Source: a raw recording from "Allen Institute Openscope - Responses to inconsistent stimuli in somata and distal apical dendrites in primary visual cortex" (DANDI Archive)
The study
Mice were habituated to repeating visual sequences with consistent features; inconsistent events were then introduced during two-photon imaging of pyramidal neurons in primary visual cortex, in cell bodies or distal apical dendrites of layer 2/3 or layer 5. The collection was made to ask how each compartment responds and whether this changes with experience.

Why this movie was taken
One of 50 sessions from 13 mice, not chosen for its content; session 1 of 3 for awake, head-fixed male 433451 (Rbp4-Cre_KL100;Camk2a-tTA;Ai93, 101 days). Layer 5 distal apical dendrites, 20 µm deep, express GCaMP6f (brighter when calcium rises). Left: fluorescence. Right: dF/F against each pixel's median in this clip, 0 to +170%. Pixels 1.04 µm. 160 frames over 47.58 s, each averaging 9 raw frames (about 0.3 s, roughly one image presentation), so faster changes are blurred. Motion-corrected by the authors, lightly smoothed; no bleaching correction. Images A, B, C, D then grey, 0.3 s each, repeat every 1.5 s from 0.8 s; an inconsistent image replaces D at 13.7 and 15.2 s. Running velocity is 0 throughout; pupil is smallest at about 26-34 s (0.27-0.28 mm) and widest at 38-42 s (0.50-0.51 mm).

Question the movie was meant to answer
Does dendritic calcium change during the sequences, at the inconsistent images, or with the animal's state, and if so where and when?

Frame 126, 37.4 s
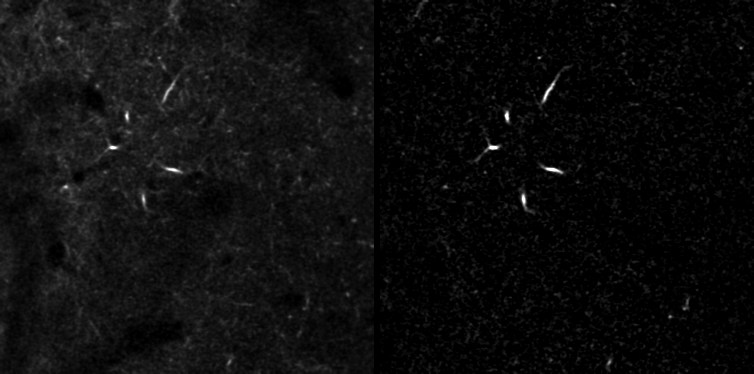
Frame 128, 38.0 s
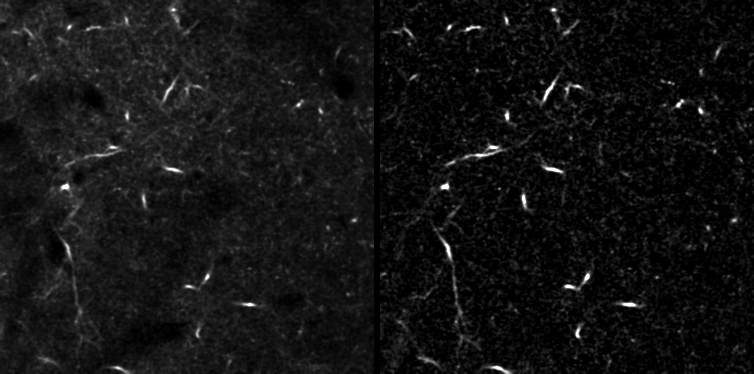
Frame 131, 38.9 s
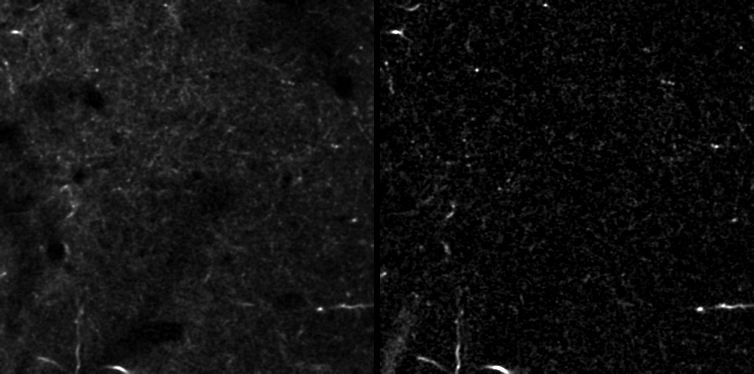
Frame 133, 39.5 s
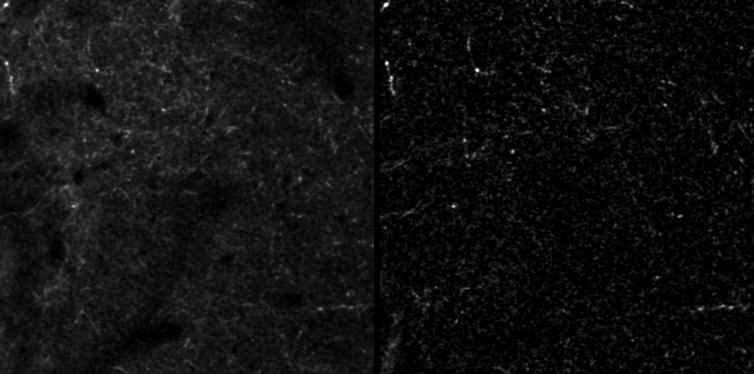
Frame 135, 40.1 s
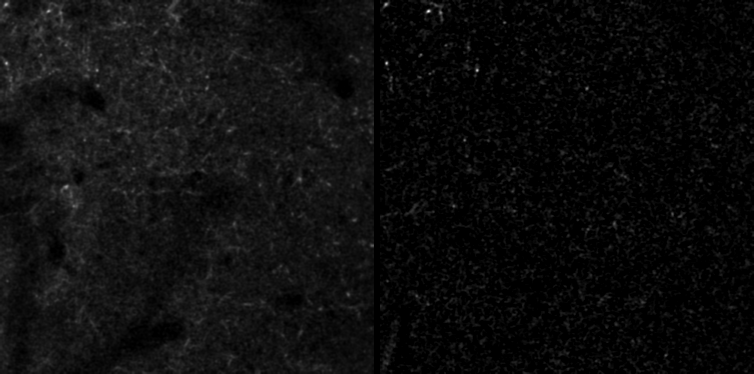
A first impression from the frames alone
Layer 5 tufts join the broadest event in a roughly centre-to-margin order over about 1.5 s as the pupil reaches its widest. The central fork set is bright at 37.4 s and left branches join at 37.7 s. Lower-middle, top and right segments follow at 38.0 s, and edge processes (lower right, bottom, upper left, left) are the last still bright at 38.9-39.2 s. Early members are dimming while late members rise, so a single simultaneous network event does not explain it. A spike crosses one tuft in milliseconds, so successive neurons or successive inputs are needed. A slow spread of excitability, perhaps neuromodulatory, is a guess. A progressive axial tilt or a chance order among few neurons are real alternatives.

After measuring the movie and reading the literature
Dendrites join one burst group by group
In one broad calcium burst as a resting mouse's pupil widened, about ten groups of dendrite branches, each perhaps one nerve cell's, lit up at staggered times over roughly a second; the apparent centre-outward order was seen in this one burst but in none of six other bursts in the same field.

Missing tests first. The 30 Hz frames, a z-stack, the cell bodies and the session's other dilations were not available, so cause and mechanism are untested.

At about 37-39 s, as the pupil rose steeply in a resting mouse, many layer 5 tuft branches in V1 brightened in the clip's largest event. The staggering is real. About ten groups start between frames 125.5 and 129.5, from the central fork to a lower-right process, and the fork fades before the last peak. One simultaneous volley is excluded at this resolution.

A loose centre-to-margin order is also present in this event. Onset rises with distance from the fork: rho 0.83 for ten bright groups (p 0.004), falling to 0.42 (p 0.03) with 22. The origin and most groups were chosen after seeing the event. The same measure in six other events of this field, two in this clip and four on later days, gives no significant positive order; three of these have eight followers or fewer.

Does activity creep through the tissue? My first answer used groups chosen partly by onset, which is circular. I therefore regrouped segments using only activity outside the event. Onset within these groups changes with distance by 0.66 +/- 0.56 ms/um (5 groups, 16 segments) or -0.16 +/- 0.60 (6 groups, 25 segments), against 4.1 across the field. A simulated spread at 4.1 ms/um, averaged and measured the same way, was recovered as 4.07; the real fork and lower-middle sets give 0.31. A slow spread through the imaged sheet would have been seen. A wave among cell bodies below, with tufts following as wholes, is not excluded.

Could processing have produced it? Averaging nine frames blurs onsets to 0.3 s but cannot create one-second differences; interpolated sub-frame values depend on pulse shape and clipping. The dF/F panel was not used for onset timing, only to find segments. The 47-s excerpt is the larger problem: it contains one such burst, and it was picked out for its look. Lateral shift is at most 0.3 px. Static structure dips from 0.85 to 0.77 at the peak, so a small brief z-shift remains possible.

The simplest account is that several neurons' tufts each fire as a whole, at scattered times, in one arousal-associated episode. Tuft-wide transients are known for V1 layer 5 (PMC6974354), and discrete units in sequence can mimic waves (PMC10942589). That a group is one neuron is inferred, best supported for the fork and lower-middle sets. What is left as new is one staggered burst. The pupil link is weak in 2-s bins (rho 0.34, p 0.11 here).

The first reader was right that successive neurons or inputs are needed and that chance order is a real alternative. The spread of excitability in the plane is not supported. Lower-middle precedes lower right in 3 of 3 recordings, but this is one pair chosen afterwards.

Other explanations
1. Slow spread of excitability or neuromodulator through layer 1 in the plane (about 4%). For: group-level rho 0.42-0.83. Against: near-zero slope within independently defined groups while the simulated wave is recovered; no neighbour effect; 0 of 6 other events.
2. Radial wave among cell bodies or trunks below, tufts following as wholes (about 10%). For: fits simultaneous tufts and the order here. Against: 0 of 6 other events. Untested.
3. Cell-specific latency in such episodes, unrelated to position (about 10%, overlaps the main explanation). For: lower-middle precedes lower right in 3 of 3 recordings (frames 127/129, 40/48, 90/95). Against: one pair picked afterwards; lag varies 0.7-2 s; left and top start about together with lower-middle in 905 but left precedes it by 0.6 frame here; fork has no peak in either other movie.
4. Successive A-B-C-D images drive successive groups (under 10% as sole cause). For: similar time scale. Against: the other sequences in the clip leave six of the ten groups without a large event; four (fork, top, upper right, upper left) have one other event each. Orientation per repeat is not given, so receptive fields are untested.
5. Axial tilt or focus change (about 3%). Against: lateral shift at most 0.3 px; groups rise and fall separately. For: static-structure correlation in inactive pixels dips from about 0.85 to 0.77 at frames 128-129 (baseline SD 0.03), so a brief small z-shift is not excluded.

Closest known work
Nearest: PMC6974354 (opened, passages). Single V1 layer 5 tufts in awake mice show widespread, highly correlated transients (sibling-branch r 0.92). Same: branches of a group rising together. Differs, and all that is left as new: the staggered order of several groups in one burst, seen once.
PMC10942589 (opened, passages): sequentially activated discrete modules can look like travelling waves. Same logic; differs in using EEG simulation and turtle cortex.
PMC5883328 (opened, passages): arousal indexed by running or pupil depolarises and then hyperpolarises V1. Same: link of V1 activity with dilation; differs: wide-field voltage, no tufts.
PMC10860604 and PMC10192216 (opened, passages): same dataset, other questions.
PMC8853659, PMC10238096, PMC11784861: openings only, not opened.

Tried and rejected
Treating 45-50 segments as independent: pseudoreplication. Automatic clustering on whole traces merged groups with different onsets. Within-group slope from onset-chosen groups: circular, replaced by independent grouping. A registration attempt failed on a software argument; brute-force matching gave correlations 0.70 and 0.65 at shifts of 5 px or less. Activity against pupil in 2-s bins: rho 0.34 (p 0.11) main, 0.33 (p 0.12) 902, 0.73 in 905; against pupil change 0.39 (p 0.06), 0.22 (p 0.30), -0.16 (p 0.45), so no firm pupil link is claimed. Segment-level Mantel was significant in two other events (main 86-91, 0.35, p 0.022; 905 at 40-48, 0.28, p<0.001), which is expected when neighbouring segments belong to one group. Other animals: 797 gave no onsets, 890 too few followers.

